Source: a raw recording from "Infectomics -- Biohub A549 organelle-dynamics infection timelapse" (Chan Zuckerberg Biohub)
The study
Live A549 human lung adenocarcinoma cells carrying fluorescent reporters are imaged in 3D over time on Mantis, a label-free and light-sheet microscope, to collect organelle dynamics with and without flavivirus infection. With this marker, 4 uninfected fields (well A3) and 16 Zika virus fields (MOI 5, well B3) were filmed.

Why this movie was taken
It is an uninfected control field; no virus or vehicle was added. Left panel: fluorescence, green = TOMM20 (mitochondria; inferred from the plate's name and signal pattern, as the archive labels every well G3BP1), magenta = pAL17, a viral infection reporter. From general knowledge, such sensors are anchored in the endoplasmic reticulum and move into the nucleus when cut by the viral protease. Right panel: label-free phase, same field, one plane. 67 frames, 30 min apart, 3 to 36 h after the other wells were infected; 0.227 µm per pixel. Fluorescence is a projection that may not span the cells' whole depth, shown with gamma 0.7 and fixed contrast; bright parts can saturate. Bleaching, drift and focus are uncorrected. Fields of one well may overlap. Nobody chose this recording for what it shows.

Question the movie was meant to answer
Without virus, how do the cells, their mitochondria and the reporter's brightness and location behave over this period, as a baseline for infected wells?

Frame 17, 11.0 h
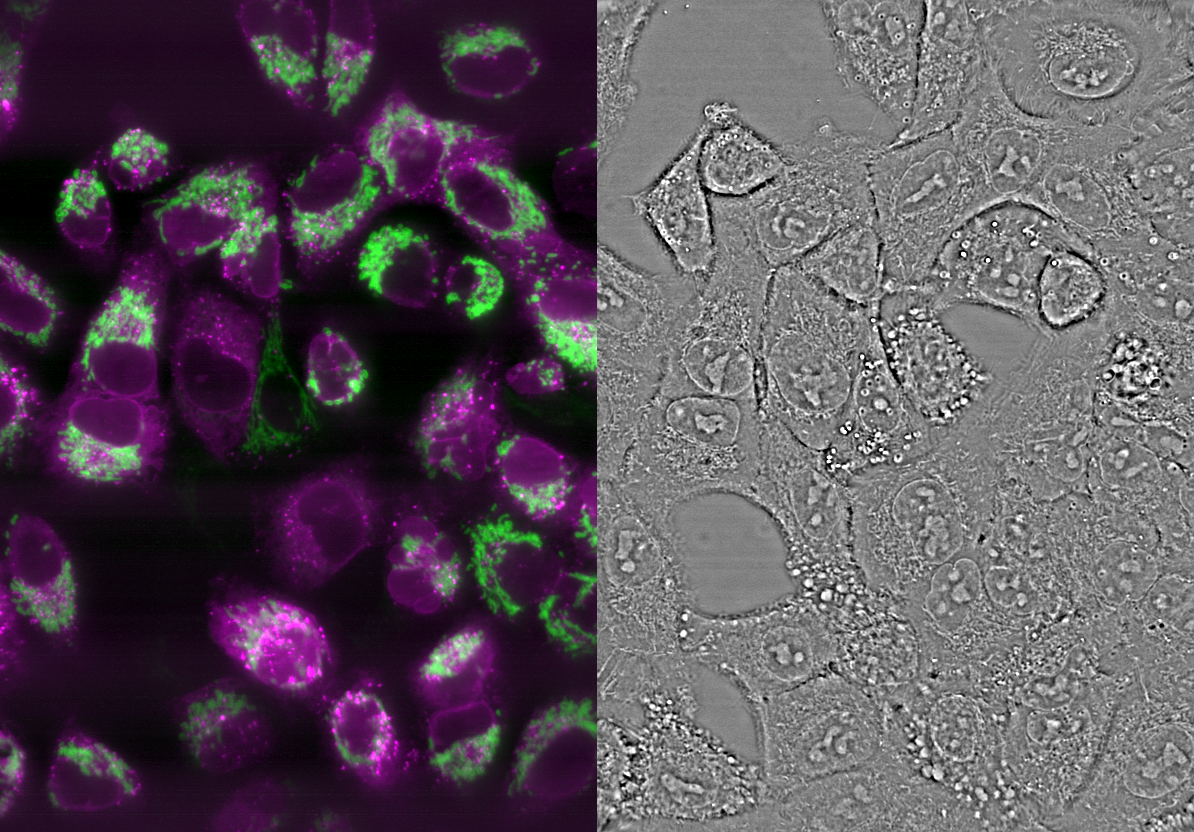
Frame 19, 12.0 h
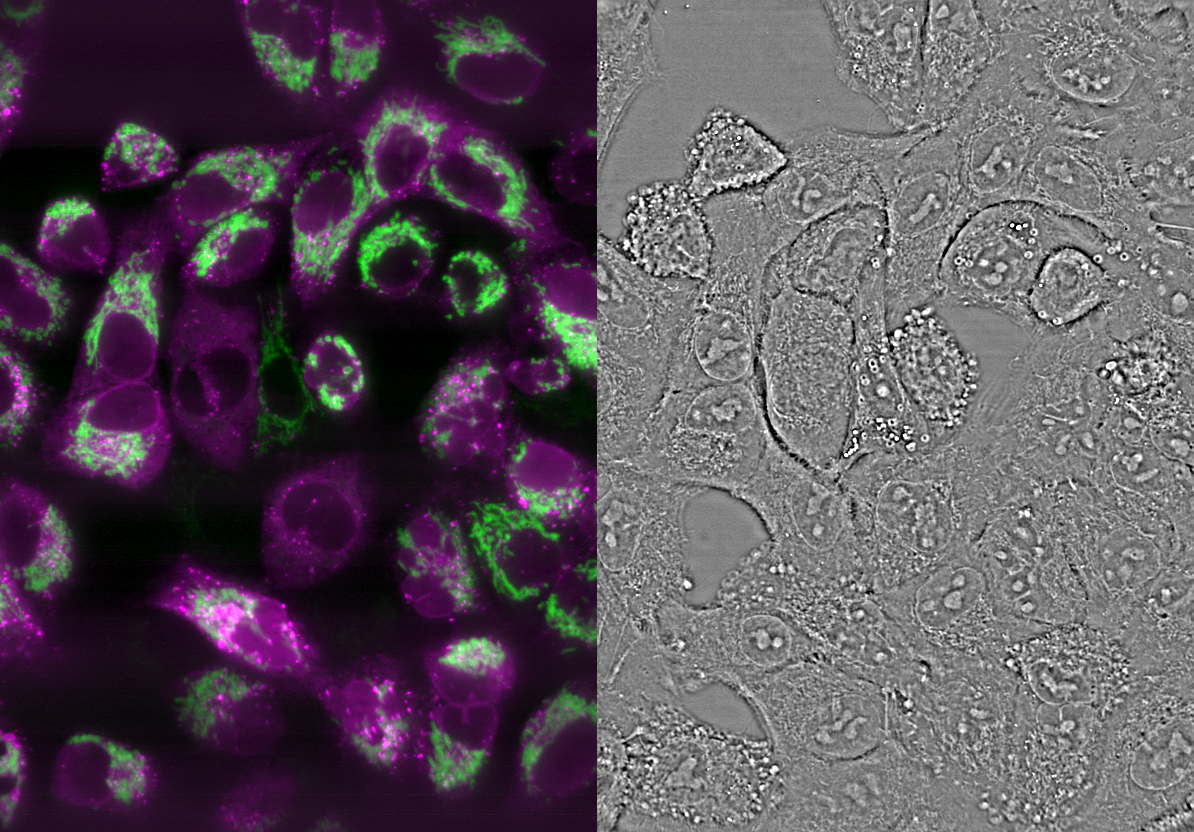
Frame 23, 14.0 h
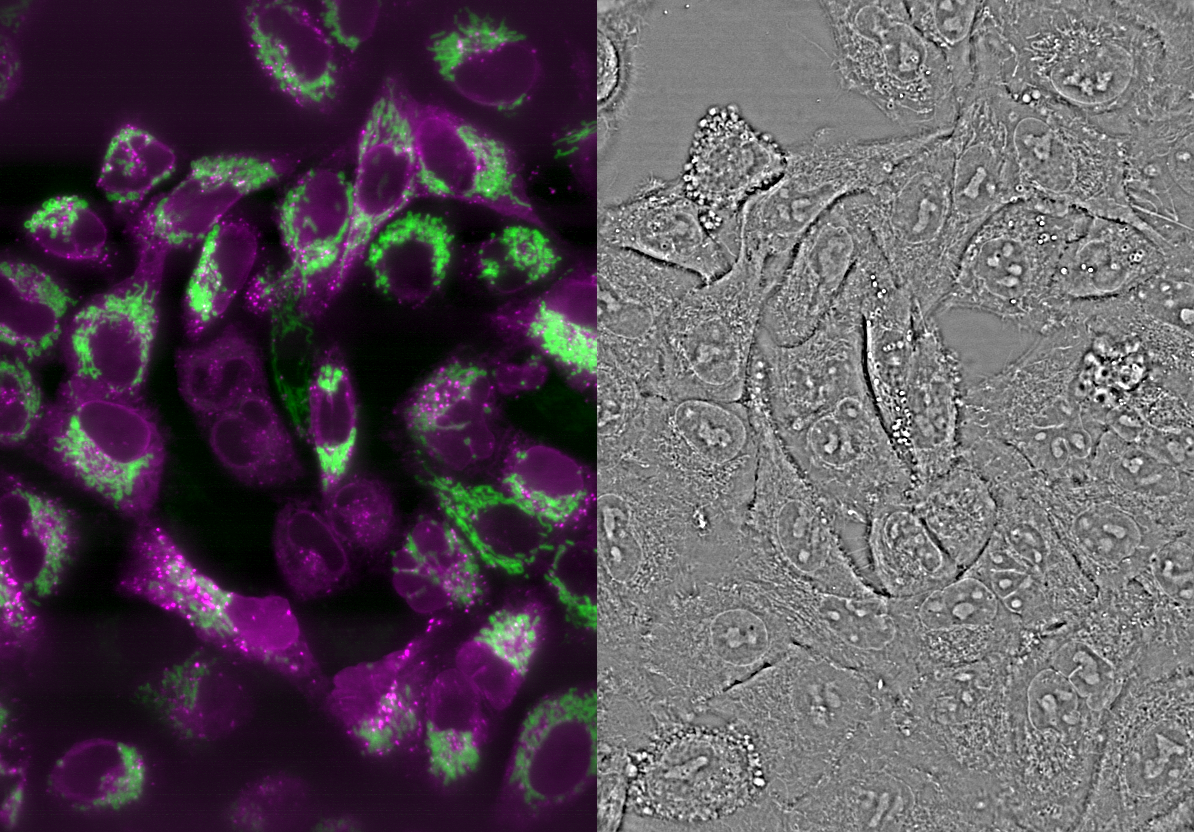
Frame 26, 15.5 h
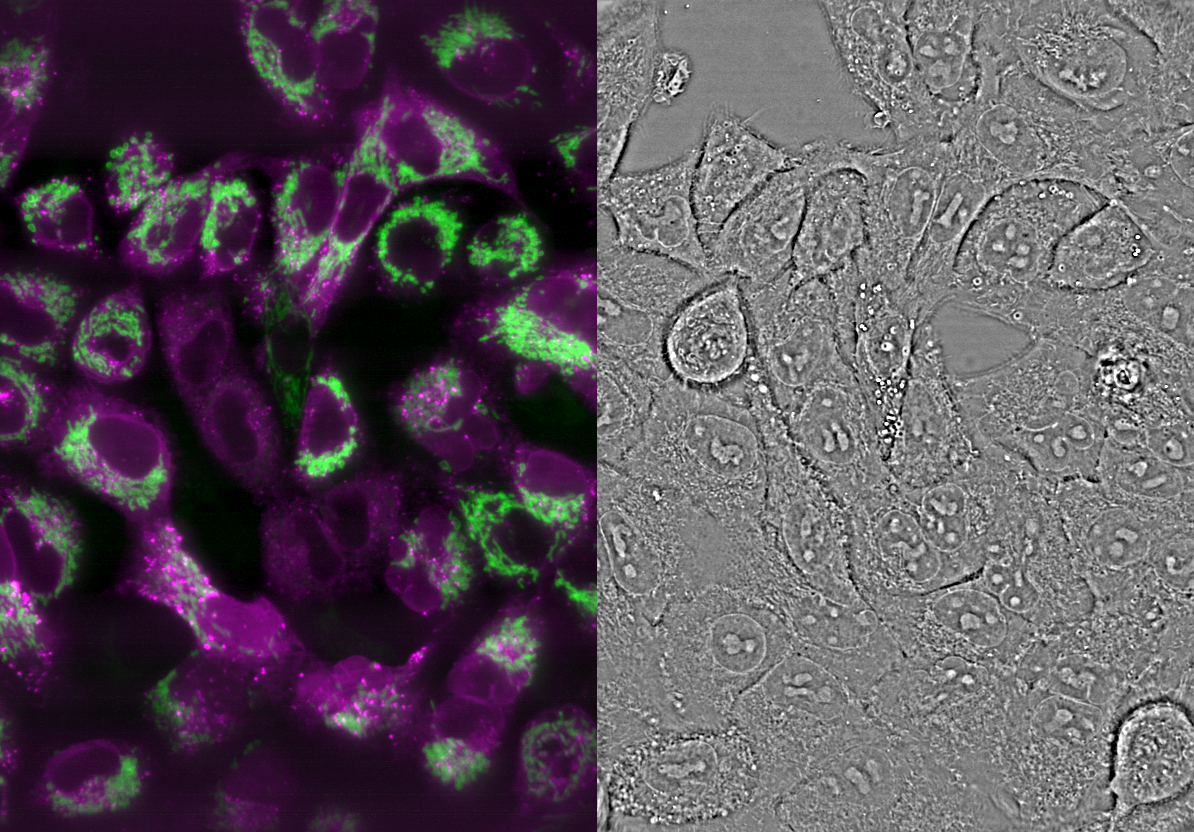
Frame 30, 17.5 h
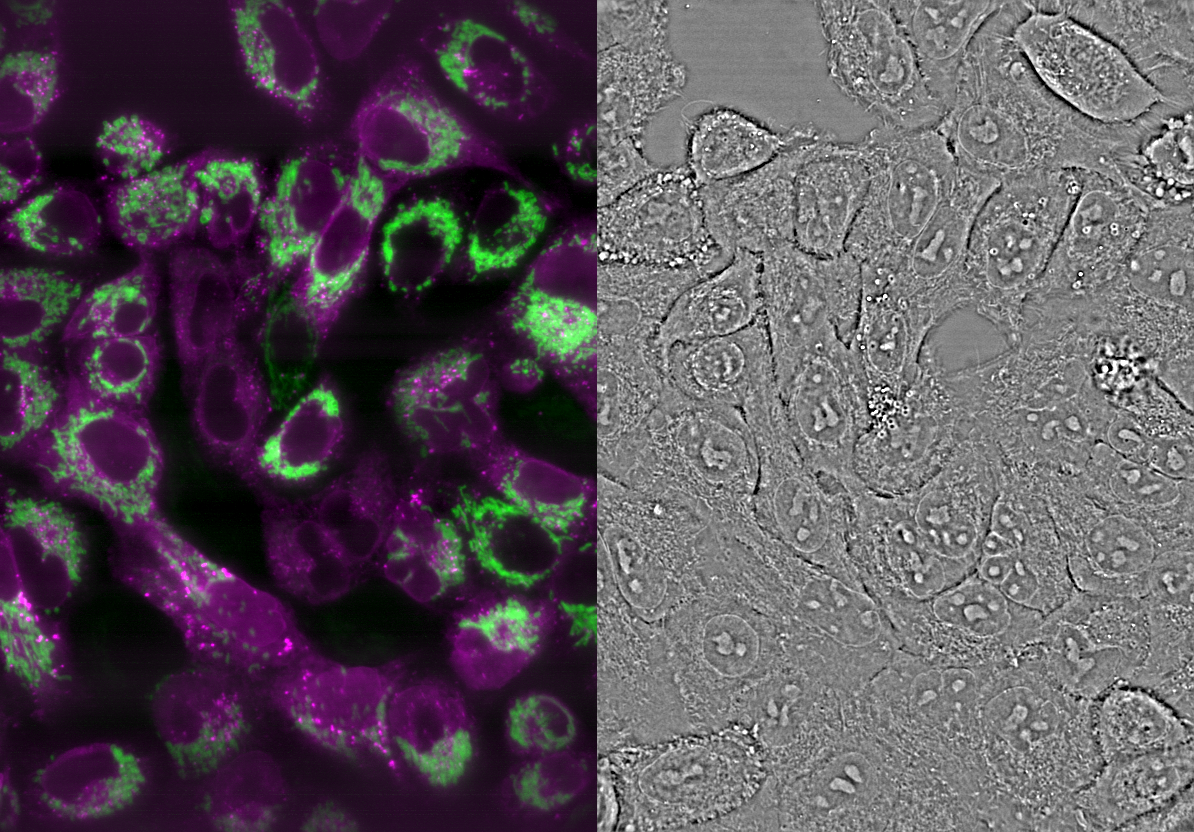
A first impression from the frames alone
Sisters of one division differ in mitochondrial form: one clumps early and later carries rings and spheres, while the other probably keeps a tubular network. At 9 h the daughters already differ, with more pAL17 puncta in the upper one. By 11 to 12 h the lower daughter's mitochondria are coarse clumps around the nucleus, well before the beads and rings recorded at 20.5 to 22.5 h, and it still has swollen rings at 36 h. The upper sister, as far as it can be followed, forms finer networks. Light dose and genotype should be nearly the same for both, so a purely field-wide cause is weakened. Unequal inheritance of damaged mitochondria or reporter load, or uneven adhesion recovery, is inference. Loss of membrane potential gives similar ring profiles in other cells.

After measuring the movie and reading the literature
Both sister cells carry ring-shaped mitochondria
In this uninfected culture, the two daughters of one division both carry swollen, ring-shaped mitochondria, as their mother already did hours before dividing, so the proposed contrast between a damaged and a healthy sister most likely comes from losing track of the upper daughter.

First, the limits: no automatic shape index I tried separated cells of visibly different form, so what follows rests on tracked images judged by eye, in one field, without 3D or a potential dye.

Two daughters are born at 9 h (frame 13) from a teardrop-shaped mother; fluorescence and phase agree. The first reader proposed that the lower daughter develops swollen, ring-shaped mitochondria while the upper one probably keeps a tubular network, hinting at unequal inheritance.

The lower half of that claim holds. The lower daughter's mitochondria form coarse clumps around the nucleus within an hour or so, are clear hollow rings by 20 to 24 h, and are still rings at 36 h.

The upper half does not. Followed frame by frame, the upper daughter does not stay above its sister. It moves up and left, squeezes past a neighbour with fine mitochondria and settles at the left of the field. The fine network above the lower daughter belongs to cells already there. The true upper daughter has coarse spheres from about 12 h, small rings by 15 to 17.5 h and unmistakable beads and hollow rings at 19.5 to 23 h, staying swollen until it nears the crop edge at about 28.5 h. One step, frame 33 to 34, spans about 15 µm, but rings were seen before it.

The mother's mitochondria are already coarse, with hollow profiles and separate rings, at 3 to 7 h. Across the field, three of three swollen mothers gave two swollen daughters, and one fine-network mother gave two daughters with mainly fine networks. None of the four pairs was discordant, though they were not randomly chosen, and one network-lineage cell shows an occasional ring.

Unequal inheritance is neither shown nor excluded. The upper daughter has a bright pAL17 patch at birth, but the TOMM20 and pAL17 ratios reverse within an hour, as expected of round cells in a partial-depth projection. Projection could also fake loops in dense clumps, but not chains of isolated closed beads lasting many frames.

The cause is untested. Untreated A549 cells are known to contain swollen, spherical mitochondria outlined by Tom20, alongside tubules (PMC7993880), which would explain rings in an uninfected well at the first frame. High reporter expression may add to it; filming light is unlikely to be the sole cause, as rings are there at frame 1.

No paper accompanies the dataset. The practical message: rings occur in this uninfected field, so rings alone should not be scored as infection damage. What may be new is only that sisters share the form, on four pairs.

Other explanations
(a) A real divergence of degree (lower daughter more swollen): about 0.15. For: late rings in the lower cell are more discrete. Against: upper rings at frames 36-41 are equally clear. My size index shows no difference but was not discriminating. (b) Unequal inheritance of damaged mitochondria or reporter load as cause of a sister difference: about 0.05. For: pAL17 patch in the upper daughter at frame 13; upper pAL17 sum is higher at frames 14-15. Against: at frame 13 the order is the opposite, and both daughters are swollen. (c) Light damage as the origin: about 0.15. Against: swollen rings are present at frame 1 beside cells with tubules. Light may still worsen them, and light before frame 1 is unknown. (d) High TOMM20 reporter expression: about 0.35, may add to A549 heterogeneity. For: two swollen lineages are among the brightest cells and the dim spindle cell is tubular. Against: the fine-network cells are only moderately dimmer (mean 0.29-0.34 against 0.28-0.48 in the sisters), and a ringed cell has 0.29; the tile correlation to brightness used an invalid detector. (e) Rings are tubules seen end-on, or overlap in the projection: about 0.05. Projection can make false loops in dense clumps, but isolated closed beads lie as chains in the image plane over many frames.

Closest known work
Nearest, PMC7993880 (opened as passages): untreated A549 cells often contain swollen spherical mitochondria ("mito-bulbs"), outlined by Tom20 antibody, alongside tubules, stable for at least four hours and varying with medium. Same: cell line, ring profile in outer-membrane Tom20, no treatment, heterogeneity. Differs: largely structured-illumination images of stained cells; I saw nothing on sister cells or passage through division in the passages read. Left as possibly new: only the sharing of the form between sisters. PMC11749337 (opened as passages): donut and spheroid mitochondria after uncoupler or drug stress; same shape, different cause. PMC4228054 (opened as passages): Myo19 loss makes daughters inherit unequal mitochondrial mass; concerns mass, not form. PMC8301041 (opened as passages): Tom20 gradients within a cell form right after division; not a sister difference. PMC11853634 (abstract opening only): light-induced pearl-necklace mitochondria in fibroblasts. PMC12322191 (abstract opening only): mitochondria segregate unequally by density and morphology in a C. elegans asymmetric division.

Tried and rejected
Donut-template detector: marked clumps and missed clear rings, rejected. Directional dip detector: scored tubular networks highest, rejected, with its tile correlations to brightness. Orientation coherence: did not separate tubular from swollen cells. Granulometry: weak separation, overlapping a visibly ringed cell and network cells; reported but not relied on. One script failed on import. Searches on TOMM20 overexpression and perinuclear clustering gave no direct precedent.

